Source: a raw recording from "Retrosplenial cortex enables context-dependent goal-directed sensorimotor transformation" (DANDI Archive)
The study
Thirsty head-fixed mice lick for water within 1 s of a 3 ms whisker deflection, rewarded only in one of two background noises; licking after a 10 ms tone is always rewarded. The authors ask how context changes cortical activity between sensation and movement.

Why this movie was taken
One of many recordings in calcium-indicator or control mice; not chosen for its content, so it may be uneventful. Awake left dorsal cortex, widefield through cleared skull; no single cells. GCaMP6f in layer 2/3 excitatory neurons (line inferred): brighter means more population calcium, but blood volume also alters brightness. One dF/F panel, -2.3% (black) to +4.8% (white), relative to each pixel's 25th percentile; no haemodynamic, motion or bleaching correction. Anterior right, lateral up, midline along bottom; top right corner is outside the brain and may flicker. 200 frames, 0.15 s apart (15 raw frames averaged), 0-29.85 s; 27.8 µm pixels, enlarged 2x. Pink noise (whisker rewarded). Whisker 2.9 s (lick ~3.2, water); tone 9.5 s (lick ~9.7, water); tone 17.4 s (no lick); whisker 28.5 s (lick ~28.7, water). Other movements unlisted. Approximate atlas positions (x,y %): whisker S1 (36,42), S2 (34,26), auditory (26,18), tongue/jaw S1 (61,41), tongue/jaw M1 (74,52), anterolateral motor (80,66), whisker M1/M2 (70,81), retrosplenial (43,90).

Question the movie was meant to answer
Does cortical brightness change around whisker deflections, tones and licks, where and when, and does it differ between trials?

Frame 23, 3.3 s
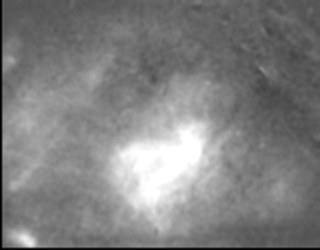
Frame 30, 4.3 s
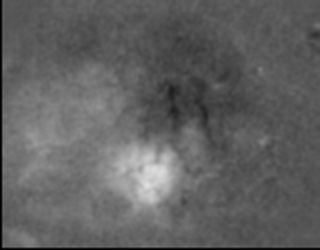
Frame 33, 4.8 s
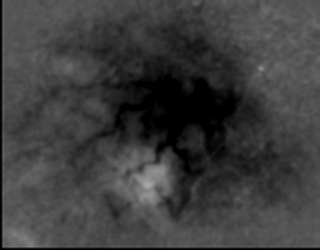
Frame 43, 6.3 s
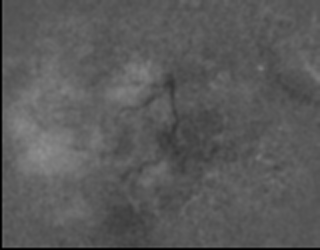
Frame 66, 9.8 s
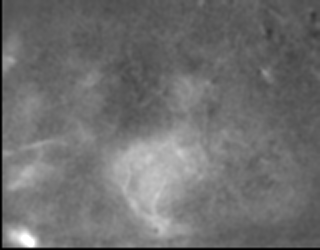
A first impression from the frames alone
Lateral whisker/face cortex dims near lick onset while limb cortex brightens. Seen in frames: at 9.8 s a soft dim patch lies beside the bright limb area. A similar patch is present at 28.9 s, and whisker S1 falls by 3.3 s with a dim area anterior to it. The 9.8 s patch is absent at 9.3 s and appears only about 0.1 s after the listed lick, earlier than the vascular-tree darkening described in the GFP control (0.5-0.9 s). At 28.9-29.4 s the local arterial branch stays bright while tissue dims. Inference: reduced layer 2/3 firing at lick start, such as movement-related suppression of whisker or perioral input or reduced whisking during drinking, is possible. Because it follows both tone-triggered and touch-triggered licks, it could hide touch responses in uncorrected averages. Exact positions vary between trials.

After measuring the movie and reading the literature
Face-cortex patch stays dark at lick start
At three of three licks in one recording of one mouse, the same small spot of sensory cortex between the mapped whisker and tongue areas stayed dim or briefly darkened while nearby cortex lit up, but similar dark spots also appear at times without a listed lick, so a lick-specific shut-down is not shown.

Tests against a lick-specific shut-down come first. Dark spots with a brighter surround at this place occur in 15 of 191 windows of this clip, 10 of them away from listed licks, and in 23 of 191 windows of the same mouse's other clip, which has no lick response to a listed trial. The map does not recur above chance at any of three licks in two other GCaMP mice. One of two licks in the single GFP mouse has comparable local contrast. The depth of the dip is ordinary for the clip.

What remains is real but narrow. When this mouse starts to lick, limb cortex brightens by up to 3.6%. A lateral patch near (44,34)% of the frame, between mapped whisker S1/S2 and tongue/jaw S1, does not follow in 3 of 3 licks. The dim area centres within about 3% of frame width in the three trials once formed, and each map is predicted by the other two (0.76-0.84). One bright, lick-free event at 18.75 s matches nearly as well, without a drop. The patch falls clearly below baseline in 2 of 3 licks: about 0.45% after the tone lick and about 1% after the last touch lick; the first is a one-frame dip. The described fall of whisker S1 by 3.3 s is the decay of an evoked response, still above baseline.

Blood does not easily explain the tone-trial dip: it ends by 0.57 s, and the main vessels turn dark only about 1-1.7 s after licks. It may explain the later spread in the last trial. GFP signals at movement onset can be large and uneven (PMC12119086), and one GFP mouse with mixed results leaves this open. Motion and stray light are also present at licks.

The simplest reading is relative sparing: a region less recruited than its neighbours, seen against ongoing fluctuations (about 55%). True layer 2/3 suppression is possible (about 20%). Lip/nose or anterior barrel identity, and reduced whisking as cause, are untested. The excerpt holds only three licks, and 0.15 s averaging cannot order events within a frame.

The source passages read concern the first 120 ms after stimulus and do not describe this. The nearest paper opened, PMC8285666, shows suppression of tongue/jaw cortex when licking is withheld, a different place and behaviour. Lick-aligned averages in GCaMP and GFP mice, with whisker video, would decide it.

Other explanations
1. Brief layer 2/3 suppression at lick start, about 20%. For: 2 of 3 absolute dips, one after a tone; tone dip over by 0.57 s; vessels not dark then. Against: ordinary size, similar dips without listed licks, no repeat above chance in other mice.
2. Blood volume, about 15% for the early dip, more for the later spread in the last trial (1.5 mm2 by 29.4 s). For: no correction; the GFP mouse shows a local patch fall to -1.23% at 1 of 2 licks, though its movement-like brightening began near the stimulus, about 0.6 s before the listed lick. Against: vessel timing; the GFP tone lick has no such contrast.
3. Brain motion or stray light, about 10%. For: midline spot and corner change at licks, GFP midline brightens +3 to +5% at once. Against: soft patch, no paired edges. One GFP mouse cannot exclude it.
4. Surround suppression by touch: not the sole cause (tone lick); may add in whisker trials (RD055 unlicked whisker trial: contrast -0.45 to -0.62).
Display or processing: subtracting a fixed per-pixel 25th percentile cannot create a time-locked change. Averaging 15 frames blurs onset by 0.15 s, so order relative to the lick within one frame is unresolved. A 30 s excerpt with three licks can by chance align ordinary fluctuations; this is the main limit. Depth mixing and scattered light can blur the patch.

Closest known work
Nearest: PMC8285666 (opened, passages). Wide-field imaging shows a rapid transient decrease in tongue/jaw sensory and motor cortex after a whisker cue, with suppressed tjM1 firing and tdTomato controls. Same: brief decrease beside excitation in a whisker/lick task. Differs: it occurs when licking must be withheld and lies in tongue/jaw areas; here it is at lick start, also after a tone, posterior to tjS1. Left as new: only a lick-aligned sparing or dip at one site in one clip, unproven.
PMC6859494 (opened, passages): wS1 and tjM1 activity in the task and around spontaneous licks; no dim patch in passages read.
PMC8788860 (opened, passages): wS1 layer 2/3 calcium in whisker and auditory hits; passages report responses, not a lick-onset dip.
PMC7332290 (opened, passages): mesoscale maps with licking; no such patch in passages read.
PMC12119086 (opened, passages): GFP changes at movement onset are comparable to sensor signals and spatially heterogeneous; supports the blood rival.
Finkel et al. 2024: in the source's reference list only; not opened.

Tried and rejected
Whisker S1 suppression below baseline in the first trial. Widely varying positions. Size alone as evidence. Lick specificity. Replication in RD055/RD047: first read as present from raw correlations, withdrawn after comparison with same-length windows. Absence in GFP: first read as clear from the map correlation, withdrawn because 1 of 2 GFP licks has high local contrast. Visible arterial darkening as cause of the tone-trial dip. Post-hoc p = 0.0002 not relied on.

